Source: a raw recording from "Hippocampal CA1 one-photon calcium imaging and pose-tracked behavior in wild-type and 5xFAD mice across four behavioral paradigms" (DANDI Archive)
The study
A collection of one-photon miniscope recordings from dorsal hippocampal CA1 of freely moving mice in open fields and a contextual fear task, made for asking how CA1 cells represent place, movement, objects and context across days, genotypes (wild-type, 5xFAD Alzheimer's model) and treatments (saline, NMDA-receptor blocker MK-801).

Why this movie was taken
One routine recording of many, not chosen for its content. A 12-month-old male 5xFAD mouse explores a round 98 cm arena on day 2 of 3, after MK-801 (0.3 mg/kg i.p.). The clip starts 389 s into the session, about 10 min after injection. GCaMP6s brightens as calcium rises in active neurons. Left: fluorescence, fixed contrast. Right: local dF/F above each pixel's 30th percentile, diffuse background removed (black 0, white +127.2%); field-wide changes show only on the left. 178 frames, 0-59.43 s, about 0.34 s apart, each averaging 10 motion-corrected, lossy-compressed frames; 2.42 µm per pixel. Behaviour is not shown; scoring gives rearing at 5.9-7.2, 17.6-18.3, 48.4-50.6 and 56.1-56.8 s, motionless 37.1-39.2 s, by the wall until 50.9 s, middle zone until 57.3 s, then centre.

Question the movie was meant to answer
Which CA1 cells change in calcium, when, and does this relate to the animal's movement or position?

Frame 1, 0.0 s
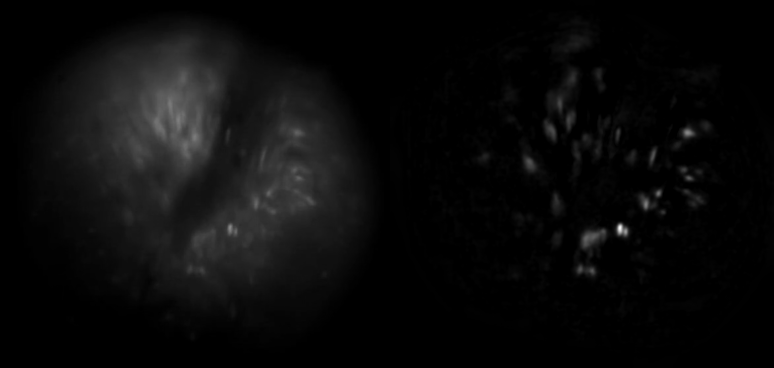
The pyramidal neurons of dorsal CA1 integrate input from CA3 and entorhinal cortex, and in a moving animal many of them fire in bursts at particular places. Each burst opens voltage-gated calcium channels, and GCaMP6s reports the calcium as a rise that takes seconds to fade, so the signal lags and smooths the spiking. Local interneurons and theta-rhythmic input normally keep only a small fraction of cells active at once. Two things may disturb this here: the amyloid pathology expected in a 12-month-old 5xFAD mouse, and MK-801, which blocks NMDA-receptor channels and, in other work, makes CA1 place maps less stable [PMC11592077]. The clip tests which cells change as this mouse, hardly moving at first (about 2 cm/s), travels along the wall.

At the start activity is sparse and uneven. A soma-sized adjacent pair is strongest in dF/F, with smaller groups active on the same side of a dark band. The band is roughly 100 µm wide, so it may be a broad vessel absorbing light, but a fold or a poorly labelled strip of tissue would look the same. Across it, tissue with a brighter baseline holds only moderately active, elongated profiles, perhaps somata or proximal dendrites blurred by out-of-focus light. Thin curved streaks on the far side may be processes. One frame cannot show whether these transients are rising or decaying, nor separate drug from genotype.

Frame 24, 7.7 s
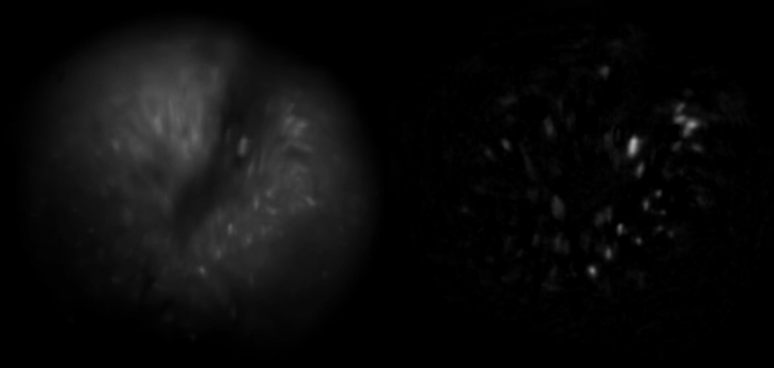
CA1 is handing activity from one set of cells to another rather than raising it everywhere. Most of the initially active cells were in decay: the bright pair fades over several seconds, one partner almost disappearing, and the broad patch beside it and the elongated profiles across the dark band also dim. The pair takes about 7 s to lose half its signal, so calcium and sensor clear slowly in this tissue and a cell can look active well after its firing stops.

Meanwhile a cell at the edge of the band rises from faint at 1.3 s to a first peak near 3.4 s, sags by 5.4 s, then climbs again to a higher level by 6.7-7.7 s. The second climb cannot come from slow clearance, so it probably fired at least two bouts.

Between 5.0 and 6.4 s several scattered cells switch on, including a neighbour of that cell and one near the lower margin, followed by a far-side cluster that is brighter still at 7.7 s. The lower-margin cell is already rising at 5.0-5.4 s, before rearing is scored at 5.9-7.2 s, so rearing did not start this recruitment. The mouse speeds up from about 4 to 7 cm/s over the same period, so movement or a change of place is as plausible, though one event cannot tell.

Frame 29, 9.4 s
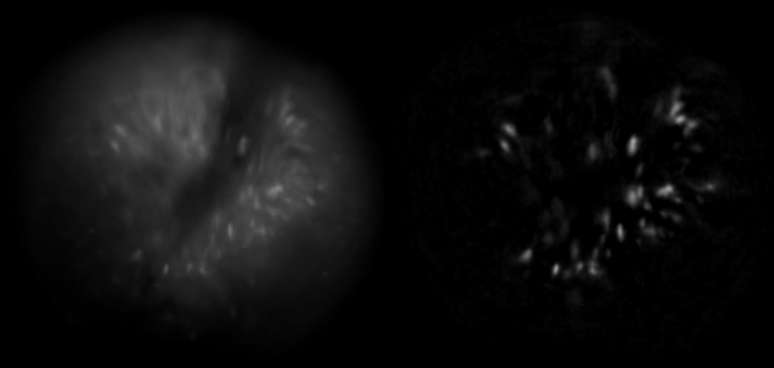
CA1 now goes beyond handing activity from one set of cells to another: many cells are recruited within about a second, and active cells clearly outnumber those at 7.7 s. Little changes until 8.4 s, when a cell near the lower margin, a pair on the opposite side of the dark band and a streak-like profile beside it begin to brighten. More lower-margin cells join by 8.7-9.1 s, then a dense group beside the band and toward the far side by 9.4 s. The same somata brighten in raw fluorescence.

This staggered onset suggests shared excitatory drive or weakened inhibition, probably not one sharp-wave ripple, which would usually be over within one frame. It starts over a second after rearing ended, but it coincides with a run along the wall: speed averages 12 cm/s from 8 to 10 s, up from 7 cm/s. Locomotor, theta-paced input or entry into new place fields is therefore a reasonable source, though one run cannot separate speed from position. MK-801 or amyloid-related hyperexcitability could also contribute.

The sustained cell dims slightly and its neighbour fades further, so they are not following the new recruitment.

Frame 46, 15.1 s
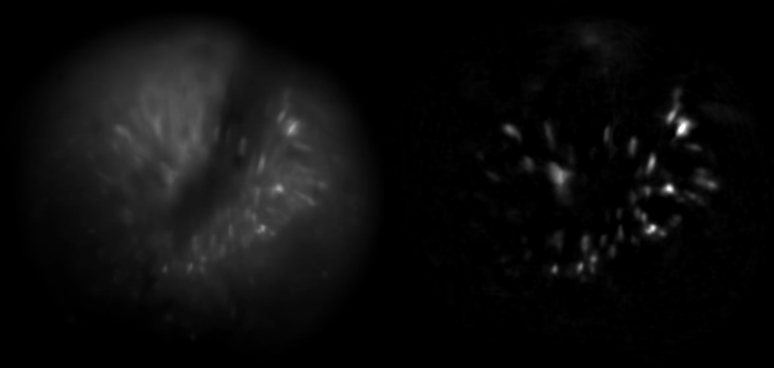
CA1 does not fall silent after the recruitment. It keeps a broad active set while its strongest members change in turn. A soma-sized focus with a dimmer neighbour, on the densely recruited side, goes from faint at 9.4 s to bright by 10.4 s. It looks steady in dF/F until about 14.1 s mainly because the display is at its limit; in raw fluorescence it peaks near 11.4 s and then fades, losing half its signal in about 6 s. That is close to the pace of other cells here, so slow clearance after a strong burst is enough to explain it. The nearby cell strengthens by 11.4 s and remains active, while a cell farther along that side rises in two steps, by about 11-12 s and again from 14 s, to its brightest near 15.1 s, which does imply renewed firing.

Others are clearing calcium: the pair beside the dark band and the long-sustained cell at its edge both decline. Across the band, a broad patch appears faintly at 14.1 s and is strong by 15.1 s, probably several blurred cells or a soma with dendrites, although a small focus shift could contribute.

No rearing is scored here, and the mouse slows to about 4 cm/s by the wall, so the active set outlasts the run. Staggered activation would fit place-tuned firing along the wall, but a single pass cannot show it.

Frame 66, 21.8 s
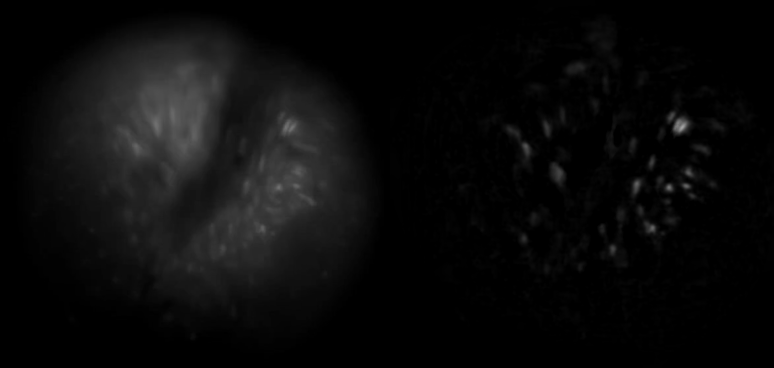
CA1 is moving from broad activity back toward a sparser, weaker state: few cells are newly recruited while most of those active at 15.1 s clear their calcium. The lower-margin cells fade first, largely gone by 17.5-18.5 s. The strong foci on the densely recruited side decline through 21.8 s with half-times of about 6 s, as slow as isolated cells elsewhere, so continued firing is not needed to explain their persistence.

The broad patch across the dark band peaks near 16.1 s, then shrinks to a soma-like oval with a fading tail. This supports overlapping sources that decay at different rates. The brightest focus resolves into two parallel profiles by 19.5 s, as if a neighbour becomes visible while its partner dims.

Some cells do switch on. Two near the lower side are bright by 17.5 s, about when rearing begins, so rearing itself probably did not trigger them. A band-edge cell and a long streak beyond the oval patch follow at 18.5-19.5 s. This second rearing brings no widespread recruitment, which weakens rearing as a general drive. Nor does the run at 11 cm/s from 16 to 18 s, which weakens running speed alone; where the mouse is along the wall could still matter.

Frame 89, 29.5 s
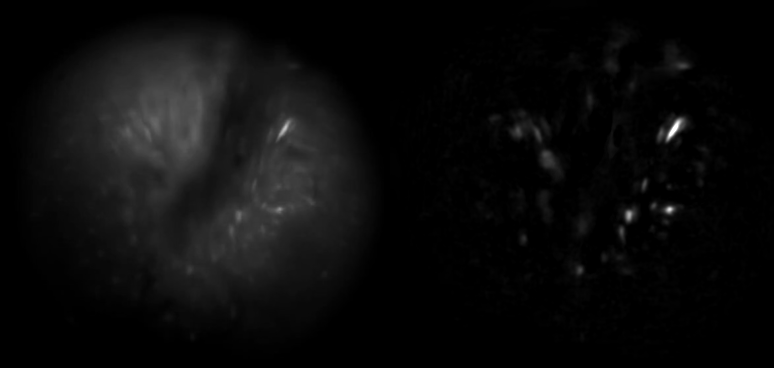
CA1 now concentrates its activity in fewer, much stronger cells, so the earlier drift toward a weaker state does not continue. Between 23.2 and 24.5 s, a compact soma near the band's lower edge, a small cluster beside it and a band-edge cell switch on nearly together, while much of the dense group around them dims. So coordinated a swap suggests a change in shared input, with inhibition perhaps suppressing neighbours. It comes just before or at the start of the fastest run of the clip, 15 cm/s from 24 to 26 s after about 3 cm/s, so input linked to running or to a new wall segment is a good candidate.

The compact soma then fades gradually through 29.5 s, as expected for clearance after a burst. The paired focus was already giving way to one elongated profile at 23.2 s. That profile fills the dF/F range from 24.5 to 29.5 s, but in raw fluorescence it peaks near 25 s and slowly dims, somewhat more slowly than most cells here, so any firing after the peak was probably weak.

Across the band, two slender profiles peak around 24.5 s and decay, while the oval patch fades, then returns by 28.2-29.5 s. No rearing is scored.

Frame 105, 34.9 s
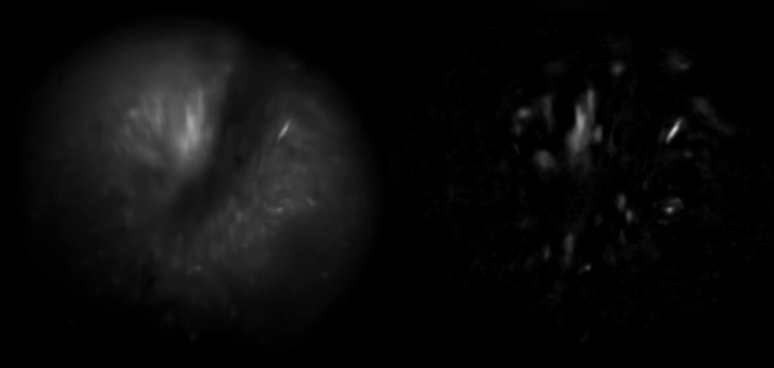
CA1 shifts its activity across the dark band: neurons on the brighter-baseline side are recruited in sequence while the cells that dominated at 29.5 s clear their calcium. A slender profile beside the band is faint at 32.2 s and clear by 33.2 s, along with a second one farther from the band. A compact neighbour joins by 33.9 s, and by 34.9 s a much brighter, broader patch overlaps the first profile. Raw fluorescence rises there too. The stepwise growth suggests several neurons or dendrites firing in turn, blurred together, rather than one cell. The oval patch fades until 33.9 s, then returns, so that source probably fires in repeated bouts.

The very bright elongated cell keeps dimming slowly yet stays sharp, so it is probably clearing calcium, and a large focus shift is unlikely. The compact soma dims further.

No rearing or scored immobility occurs here. The mouse moves along the wall at 6-8 cm/s and slows to about 4 cm/s by the end, so the switch does not follow a burst of running; a change of place could still contribute.

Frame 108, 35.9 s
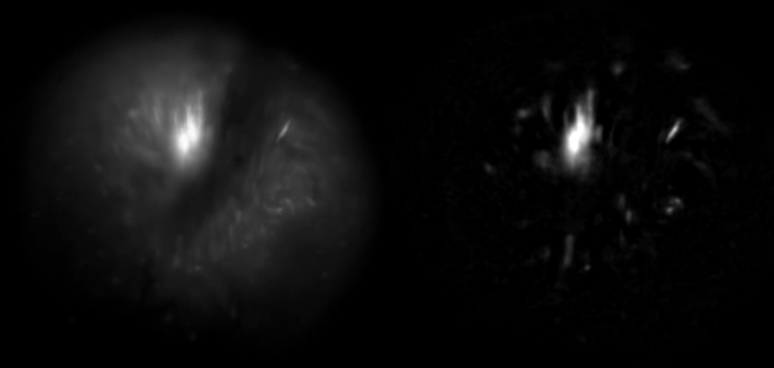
CA1 is now driving one local group of neurons hard while the rest of the field stays quiet or clears calcium. The patch beside the dark band climbs at every step, and its strongest part moves from the upper profile at 34.9 s to an adjoining lower source by 35.3-35.6 s. By 35.9 s this saturates the dF/F display, and raw fluorescence rises sharply too. A core much broader than a single soma, with slender profiles extending from it, supports several overlapping neurons or a deeper soma with dendrites, enlarged by scattered light. A rise lasting about a second suggests continued burst firing or added cells.

The oval patch fades and the bright elongated cell keeps dimming, so this is not field-wide drive. Local disinhibition or 5xFAD-related hyperexcitability could contribute, as could strong place-tuned input. No front is visibly spreading across the tissue, so a spreading depolarization is not supported so far. Scored immobility begins only at 37.1 s, so the rise precedes it. The mouse has slowed from 6-8 to about 4 cm/s, so the event ignites during slow movement, not during a run.

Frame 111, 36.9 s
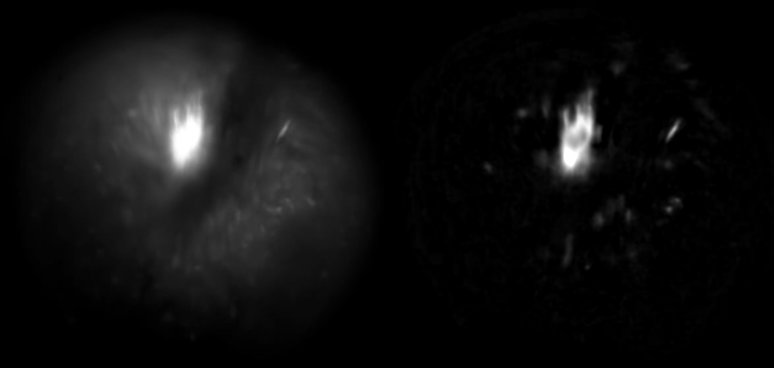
The local CA1 group keeps gaining calcium instead of clearing it, so firing has probably continued or drawn in overlapping neighbours for about two seconds since 34.9 s. Raw fluorescence brightens and broadens at each step, the lower source becomes the strongest in dF/F, and slender profiles at the opposite end brighten, perhaps dendrites or adjacent cells. The dimmer oval inside the patch from 36.6 s probably does not mean cells falling silent: raw signal there is at its brightest, so detector clipping over a bright baseline or background removal could produce it.

Across the dark band, a few cells near its edge switch on weakly at 36.6 s and persist, while the far-side streaks and small foci fade. The drive therefore remains mostly local. The patch widens only modestly, with no front crossing the tissue, so strong local bursting, possibly hyperexcitable, still fits better than spreading depolarization. All this precedes scored immobility at 37.1 s.

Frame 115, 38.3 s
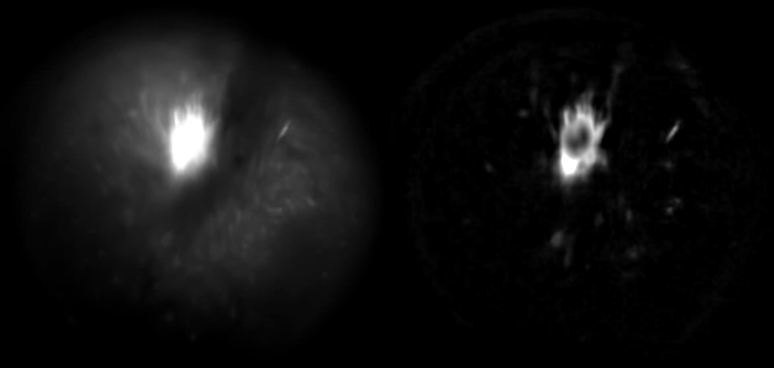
The overdriven CA1 group keeps accumulating calcium and now involves more of its surroundings. Raw fluorescence broadens step by step, and slender processes flanking the core brighten in turn: a short one on the side facing the dark band strengthens from 37.6 s, and by 38.3 s it continues as a thin strand running well beyond the patch, with a fainter one on the opposite flank. These are probably dendrites of the firing neurons or of newly recruited neighbours. The dF/F core darkens while raw signal there stays at maximum, so it more likely reflects clipping and background removal than silenced cells.

Calcium rising for over three seconds without clearance looks less like an ordinary place-related burst and more like abnormal local discharge. The outward growth makes an early spreading event harder to dismiss, though no front has crossed the tissue. The growth continues through the start of scored immobility at 37.1 s, so stopping did not trigger it. Elsewhere, a soma across the band's lower end switches on at 37.6 s while the weak band-edge cells fade.

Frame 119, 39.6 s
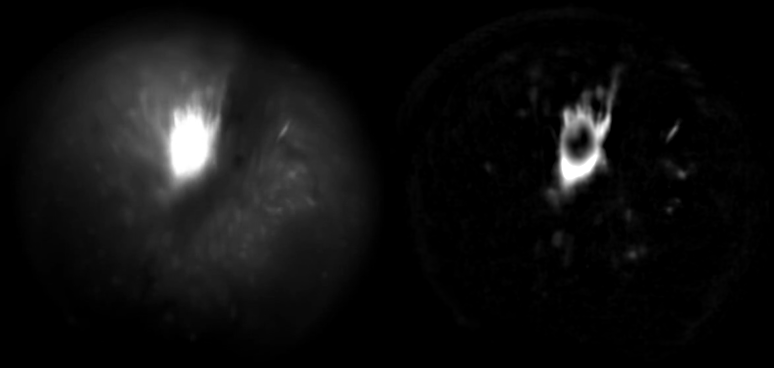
The overdriven CA1 focus is still gaining calcium, and it now expands unevenly instead of discharging as a fixed group. Two sources at its lower end merge into one saturated crescent by 38.9 s, the lower edge moves outward by about 20 µm over the interval, roughly 15 µm/s, and a dim patch appears just beyond it at 39.3-39.6 s. The strand beside the dark band strengthens steadily, while the faint one on the opposite flank fades. Selective process brightening suggests real recruitment of neighbouring cells or dendrites, although scatter from the saturated core may widen its margin.

Five seconds of accumulation in a confined, slowly creeping patch looks abnormal. Seizure-like discharge is possible, but size, plateau and pace best match the calcium microwaves reported in CA1 after viral GCaMP expression, which are 200-300 µm across and move at 5-25 µm/s [PMC11265795]. A spreading depolarization fits less well: it travels at about 40 µm/s in mouse cortical slices, where MK-801 blocks its initiation [PMC10408042], and here distant tissue is not engulfed. Across the band, only a small far-side source brightens, while the streak dims slightly.

Growth continues past the end of scored immobility at 39.2 s, so it tracks neither stopping nor its end.

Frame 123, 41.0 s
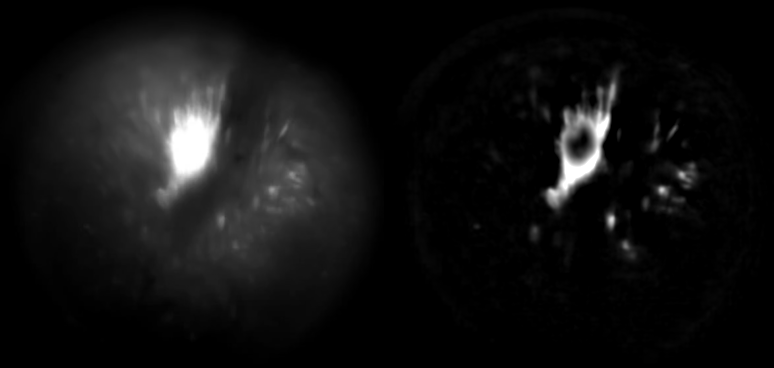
CA1 now has two things under way: the overdriven focus adds an outlying source, and cells across the dark band begin firing separately. The dim patch beyond the focus's lower end brightens in place at every step, and by 41.0 s it is a distinct lobe joined to the crescent, clear in raw fluorescence too. This favours recruitment of a neighbouring cell or cells over scatter alone. Meanwhile the saturated core stops widening and shrinks by about a tenth from its size at 39.6 s, and the summed signal of the focus levels off near 40.6 s. The event is therefore moving on toward its lower end rather than growing everywhere, although clipping hides the core's true peak.

On the densely recruited side, a compact cell by the band appears at 40.3 s and is bright by 41.0 s, while a far-side cluster and a slender profile join from 40.6 s. Quiet tissue separates them from the focus, which weakens the case for spreading depolarization. They start about a second after scored immobility ended, as speed recovers from 2 to about 6 cm/s, so renewed movement could drive them, as could shared excitatory input or synaptic spread from the focus.

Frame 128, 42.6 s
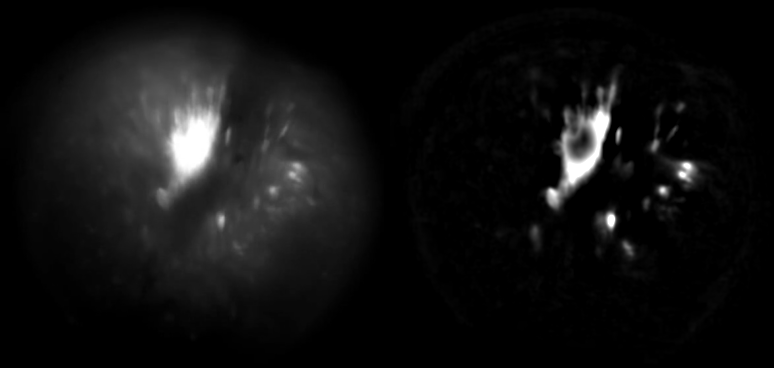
The overdriven CA1 event is shifting toward the dark band rather than simply stopping. Its summed calcium has passed its peak, its saturated raw core shrinks, and the upper, outer part is clearing, but the flank facing the band is still gaining calcium: its raw signal is well above that at 39.6 s and rises through the interval. The flanking processes stand out more separately, and the lower crescent stays saturated. The outlying lobe holds its position with no new tissue recruited beyond it. Neighbouring parts that peak one after another within a confined patch fit a slowly travelling local calcium event, such as a microwave, better than a fixed discharge, or a spreading depolarization, which would be expected to keep advancing into fresh tissue.

Across the band, separate cells gain calcium. The compact cell by the band saturates dF/F, with a dim neighbour joining from 41.6 s; an elongated band-edge cell rises steadily from 41.0 s, and the far-side cluster resolves into two bright somata by 42.0 s. A nearby compact cell barely changes, so recruitment is selective. Speed is about 6 cm/s until 42 s and then 2 cm/s, so brief renewed movement may have helped, but the cells keep brightening as the mouse slows; synaptic drive from the focus remains possible.

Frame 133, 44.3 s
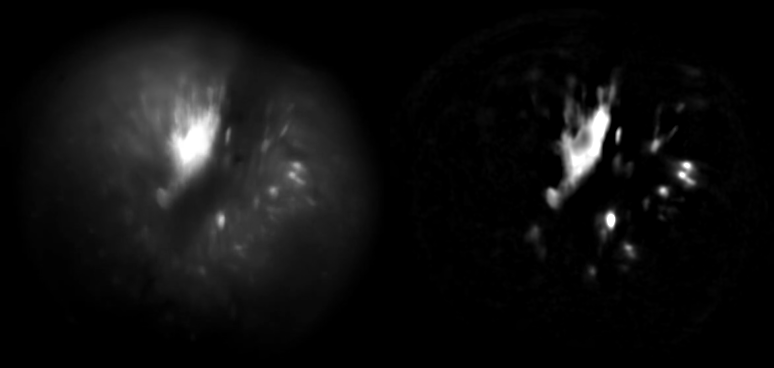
The overdriven CA1 event passes over into overall clearance, one part after another. The flank facing the dark band still gains calcium until about 43.6 s, while the upper part, the lower crescent and the outlying lobe are already dimming, so that flank ends up brightest. The clipped raw core shrinks at nearly every step, and the lower crescent drops out of saturation by 44.3 s. The dark dF/F core fills in as raw fluorescence falls, so it is not renewed firing there; this supports the earlier view that clipping and background removal made the hole. The decline is no slower than in single cells of this field, which take about 3-9 s to lose half their signal, so it needs no unusually heavy calcium load.

Across the band, activity continues independently: the compact cell stays saturated, the far-side pair persists with a short process brightening beside its lower soma by 44.0-44.3 s, and a small lower-margin cell switches on at 44.0 s. Continued cell-by-cell activity there, with no advancing front, favours a contained local event over spreading depolarization. The mouse moves only 2-3 cm/s here, with no rearing or immobility scored to explain the decline.

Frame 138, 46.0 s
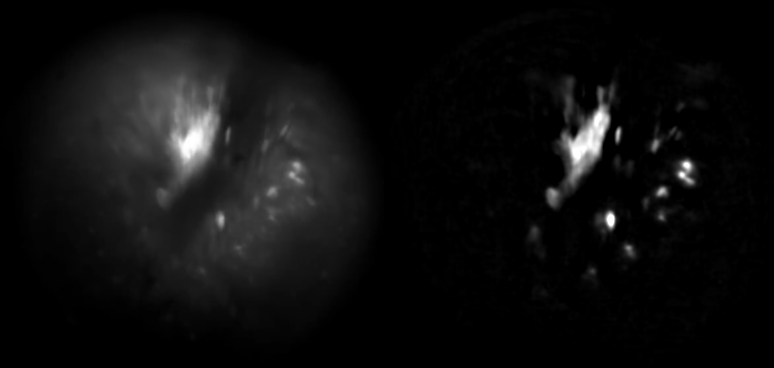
The overdriven CA1 group keeps unloading calcium, with no sign of renewed discharge or outward recruitment. Its clipped raw core shrinks to a small remnant by 46.0 s, and its summed signal is down to somewhat under half of its peak. In dF/F the side facing the dark band falls out of saturation and separates into parallel strands, while the dark centre nearly fills in, as expected if clipping had hidden the peak. The lower stalk and outlying lobe dim in place. This takes about 5 s to halve, within the range of ordinary single cells in this tissue. What sets the event apart is its size, brightness and seconds-long rise rather than its decay.

Across the band, firing remains selective. The compact cell is still brightening in raw fluorescence until about 45 s, so it fired until then, and only afterwards begins to fade; the far-side pair is already dimming slowly. Branching processes nearby and the small lower-margin cells fade, while a mid-group soma broadens from 45.0 s, probably as an adjoining cell becomes active. This tissue neither brightens en bloc nor falls silent, which again argues against spreading depolarization. No rearing or immobility is scored here.

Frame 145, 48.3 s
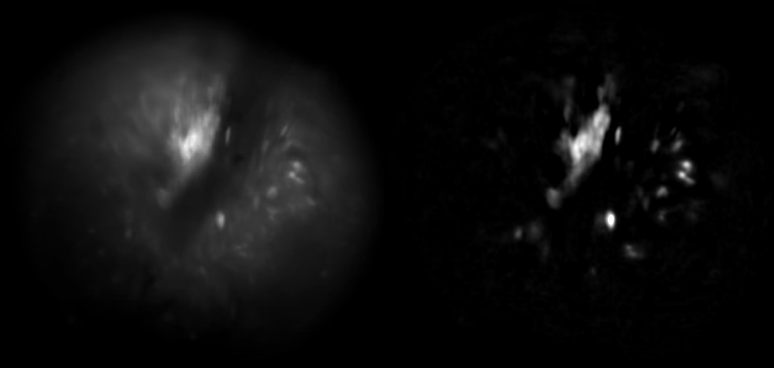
The overdriven CA1 group is still clearing calcium, about seven seconds after its decline began, with no second discharge. Its raw core leaves clipping almost entirely by 48.3 s, and the dF/F body separates into parallel profiles that dim together with the stalk and lobe. This supports several overlapping cells or dendrites clearing at the slow pace that is usual in this tissue.

Across the band, most active cells weaken: the far-side pair and mid-group soma fade gradually, and the compact cell, though still saturated in dF/F, loses raw fluorescence, so its firing has probably ended or slowed. One profile beside the far-side streak instead brightens from about 46.3-47.0 s.

Beyond the lobe, separated from it by quiet tissue, a faint patch broadens by 47.7 s and a small cell beside it switches on at 48.0-48.3 s. That gap suggests separate recruitment rather than an advancing front, though synaptic drive from the focus is possible. These changes begin before rearing at 48.4 s, so rearing itself did not start them. The mouse moves at about 8 cm/s from 46 to 48 s, after 3 cm/s, so movement or a change of place is another candidate.

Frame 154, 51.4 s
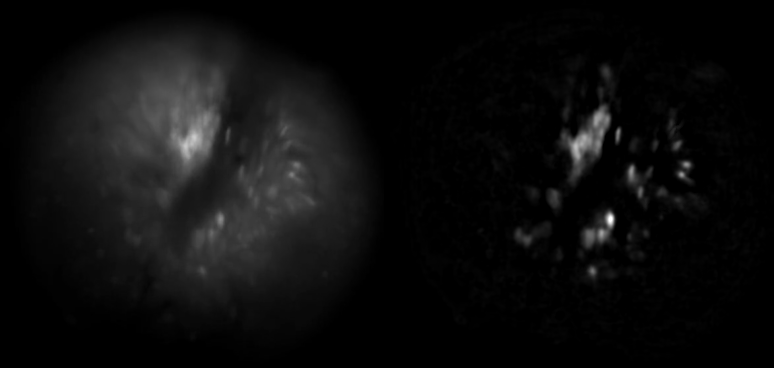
CA1 is recruiting a new, scattered set of cells on both sides of the dark band while the overdriven focus keeps unloading calcium. By 49.0 s a slender band-edge profile and a soma below the compact cell appear, and both strengthen through 49.7 s. Beyond the outlying lobe, more cells brighten by 49.4 s, as does a fan of thin far-side processes. Near-simultaneous onsets at separated sites suggest shared excitatory input rather than spread from the focus, which is dimming as its stalk fades away from the lobe.

This wave falls within rearing at 48.4-50.6 s, when the mouse travels only about 2 cm/s, so running does not explain it. The first scattered recruitment had begun before its rearing, and the second rearing recruited few cells, so rearing is not a consistent drive either.

A smaller step follows at 51.0-51.4 s: a cell between that soma and the compact cell switches on, and a lower-margin cell strengthens. The mouse leaves the wall at 50.9 s at about 10 cm/s, so a change of place or speed is plausible, though one crossing cannot establish it. The compact cell stays saturated in dF/F but keeps dimming in raw fluorescence, so it is probably clearing calcium rather than still firing.

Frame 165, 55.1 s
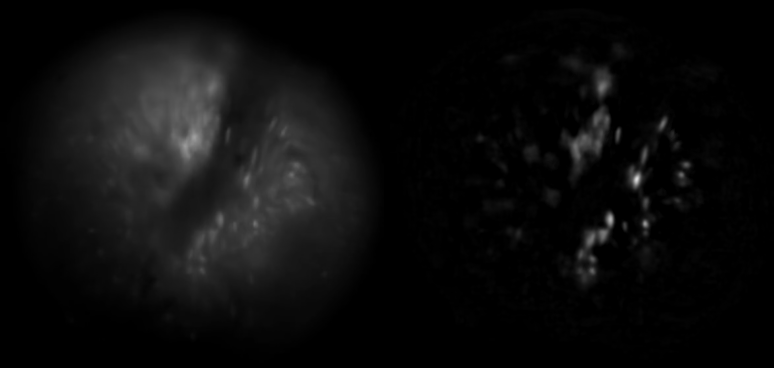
CA1 now activates successive small sets of cells on both sides of the dark band as the mouse crosses the middle zone. By 52.0 s the two cells beside the compact cell brighten sharply and lower-margin cells join. By 52.7 s small scattered cells appear on the outer side of the old focus, visible in raw fluorescence too, but most dim by 55.1 s, consistent with brief firing.

Across the band, a soma switches on by 53.7 s and peaks near 54.4 s. At 55.1 s slender profiles light up roughly in line with it, either its dendrites or separate cells. The compact cell finally leaves the dF/F limit, continuing the slow fade already visible in raw fluorescence.

No rearing is scored here and the mouse moves at about 5-10 cm/s, so the turnover fits changing place or movement better, though one crossing cannot prove tuning. The overdriven group keeps dimming, but a patch beyond its upper end brightens at 55.1 s. This could be separate firing or the start of new local recruitment; it is too early to tell.

